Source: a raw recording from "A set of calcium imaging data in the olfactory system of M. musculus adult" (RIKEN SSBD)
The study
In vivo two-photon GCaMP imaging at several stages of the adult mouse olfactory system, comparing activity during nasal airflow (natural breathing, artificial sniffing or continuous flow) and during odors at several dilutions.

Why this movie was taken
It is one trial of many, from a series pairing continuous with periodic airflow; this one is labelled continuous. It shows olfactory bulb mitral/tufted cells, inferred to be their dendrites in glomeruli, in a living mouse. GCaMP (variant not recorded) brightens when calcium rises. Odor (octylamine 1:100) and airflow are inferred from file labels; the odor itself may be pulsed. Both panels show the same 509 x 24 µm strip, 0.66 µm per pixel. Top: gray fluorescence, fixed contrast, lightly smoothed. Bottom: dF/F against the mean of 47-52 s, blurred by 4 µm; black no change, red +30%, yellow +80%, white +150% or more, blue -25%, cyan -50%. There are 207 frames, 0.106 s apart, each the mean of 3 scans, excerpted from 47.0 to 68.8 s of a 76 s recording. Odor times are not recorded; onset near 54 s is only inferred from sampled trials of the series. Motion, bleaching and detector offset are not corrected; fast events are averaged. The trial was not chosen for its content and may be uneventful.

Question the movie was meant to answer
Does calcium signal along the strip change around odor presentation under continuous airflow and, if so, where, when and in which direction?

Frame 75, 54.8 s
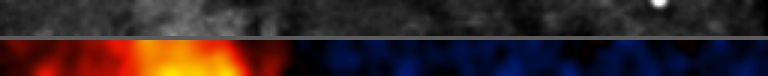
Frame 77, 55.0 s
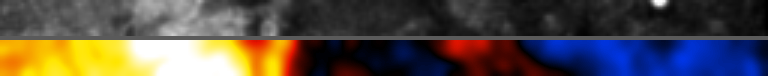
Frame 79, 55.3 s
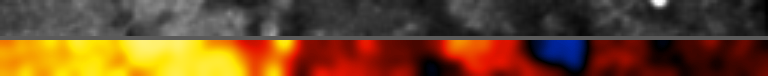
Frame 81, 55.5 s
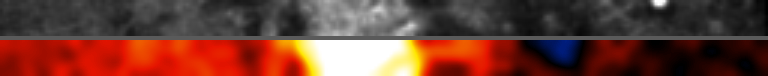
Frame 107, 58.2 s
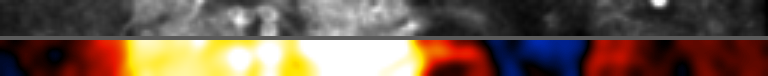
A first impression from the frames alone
A territory answers only the first pulse of the train, then stays almost silent while its neighbour follows every pulse. Seen: the far-end dendrites rise to about 60-90% above baseline at 55.0-55.3 s, fall to about 20-30% by 55.5 s and are near baseline by about 56.0 s. The adjoining first glomerulus keeps pulsing to 130-140% through 60.6 s, and the border between them stays sharp from 55.7 s. Inference: this looks like an onset-only glomerulus that marks odor arrival. It could come from very fast adaptation or depolarisation block of one receptor type, presynaptic GABA-B or dopamine inhibition, or lateral inhibition from the neighbouring glomeruli. Its decline begins before mid-strip fires, so mid-strip does not start it. The summary reports the brief response but does not explain it.

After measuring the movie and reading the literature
One glomerulus answers only the first odor pulse
In 4 of 4 recordings of what is probably one field in one mouse, a patch that is probably one glomerulus responds strongly to the first of ten odor pulses and only weakly or not at all beyond its usual airflow response from the third on, while the patch next to it follows all ten.

The cause is untested: there is no axon imaging, drug, lower dilution, air-only trial or odor sensor trace. What follows counts one territory, probably one glomerulus, in four trials of apparently one field.

Two adjoining territories meet at a sharp border. In 4 of 4 movies both respond to the first of ten odor pulses, and only one keeps responding strongly. In the main movie the far territory reaches 0.82 dF/F, about one frame after its neighbour, and from pulse 3 its cycles are near noise (0.067 against 0.054 before odor), while the neighbour holds 1.2-1.4. After correcting for light leaking from the neighbour, no odor excess remains from pulse 3 in 3 of 4 movies; in movie 23 about 8% of the first-pulse excess remains. The observation is confirmed, with that limit.

It is not an imaging accident. Shifts at onset are at most 0.4 enlarged pixels, the far end does not saturate in gray, and no frames repeat. A static spot varies by up to 11%, much less than the response. Leak fades with distance, whereas the first response fills the territory. Averaging and excerpting cannot remove later pulses here while keeping all ten next door.

The periodic trials narrow the interpretation. In 2 of 2 the territory still follows each airflow cycle during odor, so it is not silent and not in depolarisation block. Just after odor its cycles are larger than during it in both, but remain raised later, and neither continuous trial shows first-cycle enlargement. That hints at quick release from suppression without establishing it; residual odor or a gain change would also serve.

The reader's timing argument against mid-strip inhibition fails, since mid-strip fires just before the missing second response. A better test is trial 22: mid-strip activity has mostly gone by pulses 9-10 and the far territory does not recover. The persistently active neighbour could still inhibit it. A stronger first puff also stays possible: the right end's first pulse is larger in both periodic trials, and the neighbour's peaks fall by 18-29%.

The nearest paper opened, Moran et al. 2021, already describes onset transients and highly adapting glomeruli beside non-adapting ones; a companion study shows that circuitry contributes to adaptation. Lecoq et al. 2009 and the likely source paper could not be read, so whether these traces are already plotted is unknown.

My conclusion: a repeatable example in one field, about 70% likely to be ordinary fast adaptation of unknown site. Air-only and lower-dilution trials with axon imaging would decide.

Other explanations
1. Inhibition from odor activity elsewhere, as main cause (about 0.15; as a contributor, included above through circuit feedback, more likely). For: enlarged post-odor cycles in 2/2 periodic trials. Against: no far-end recovery as mid-strip fades in 22 (and in 21 it falls to 1.4 from 5.2). G1, active throughout, is not excluded. The first reader's argument that mid-strip cannot matter because far-end decline precedes it is weak: G1 also declines between pulses, and mid-strip fires (frames 79-81) just before the missing second response.
2. A stronger first puff acting on a low-affinity glomerulus (about 0.12). For: no odor trace; G1 may be near its ceiling; G1 colour peaks drop 18, 20, 29 and 26% over the train in 21-24, and the right end's pulse 1 is bigger than its later pulses in both periodic trials (1.92 vs 1.15; 1.22 vs 0.87). Against: right-end pulses grow across the train in the continuous trials, and G1 pulse 2 is about as large as pulse 1 in 3 of 4. Not excluded.
3. Depolarisation block (about 0.02): calcium returns to baseline, cycle-following persists in 2/2 periodic trials.
4. Leak from G1, motion or focus, clipping, splicing, averaging (about 0.01 together): see observation details.

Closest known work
Nearest opened: PMC8059884 (Moran et al. 2021, opened). Glutamate onto mitral/tufted dendrites shows transient increases right after odor onset, and some glomeruli become highly adapting at high concentration while others for the same odor do not. Same: neighbouring glomeruli with different adaptation under repeated artificial inhalation. Differs: glutamate, other odors, no continuous versus periodic airflow comparison. Left as new: only this instance (octylamine, mitral/tufted calcium) and cycle-following that persists in 2/2 periodic trials.
PMC8578712 (opened in passages): blocking postsynaptic activity reduces adaptation after the initial inhalation; a cyclohexylamine example loses its initial transient. Same: an amine, circuit contribution. Differs: pharmacology, glutamate.
PMC6666444 (Lecoq et al. 2009, 'Peripheral adaptation codes for high odor concentration in glomeruli'; not open; known from its title and citation). Probably a closer precedent, unread.
PMC4585128 (abstract opening only): habituation after 30 s odor; slower.
PMC8127944 (passages): plume-evoked glomerular calcium; nothing first-pulse-only in passages seen.
PMC3610170 (passages): response amplitude depends on sniff number.

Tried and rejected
Rejected as causes: leak (distance profile and leak correction), motion/focus, clipping, repeated frames, depolarisation block, mid-strip activity as the sole suppressor. Gray amplitudes are not absolute because of the display black point; used for ordering, timing and relative cycles. Averaging 3 scans per frame, the 4 µm colour blur and the excerpt from 47 to 68.8 s cannot create a first pulse absent later, because the same processing shows all ten in G1; they do limit lag to about one frame, hide weak brief events, and hide any response after 68.8 s. A single optical plane cannot show the whole glomerulus.
Measurements against my reading: residual odor-time excess in 23; G1 drop of up to 29%; right-end first pulse larger in both periodic trials; spot up to 11% in 23 and 24; no first-cycle enlargement in 2/2 continuous trials. A post-odor dip in the continuous trials (-0.11, -0.15) is shared with G1 and not interpreted.

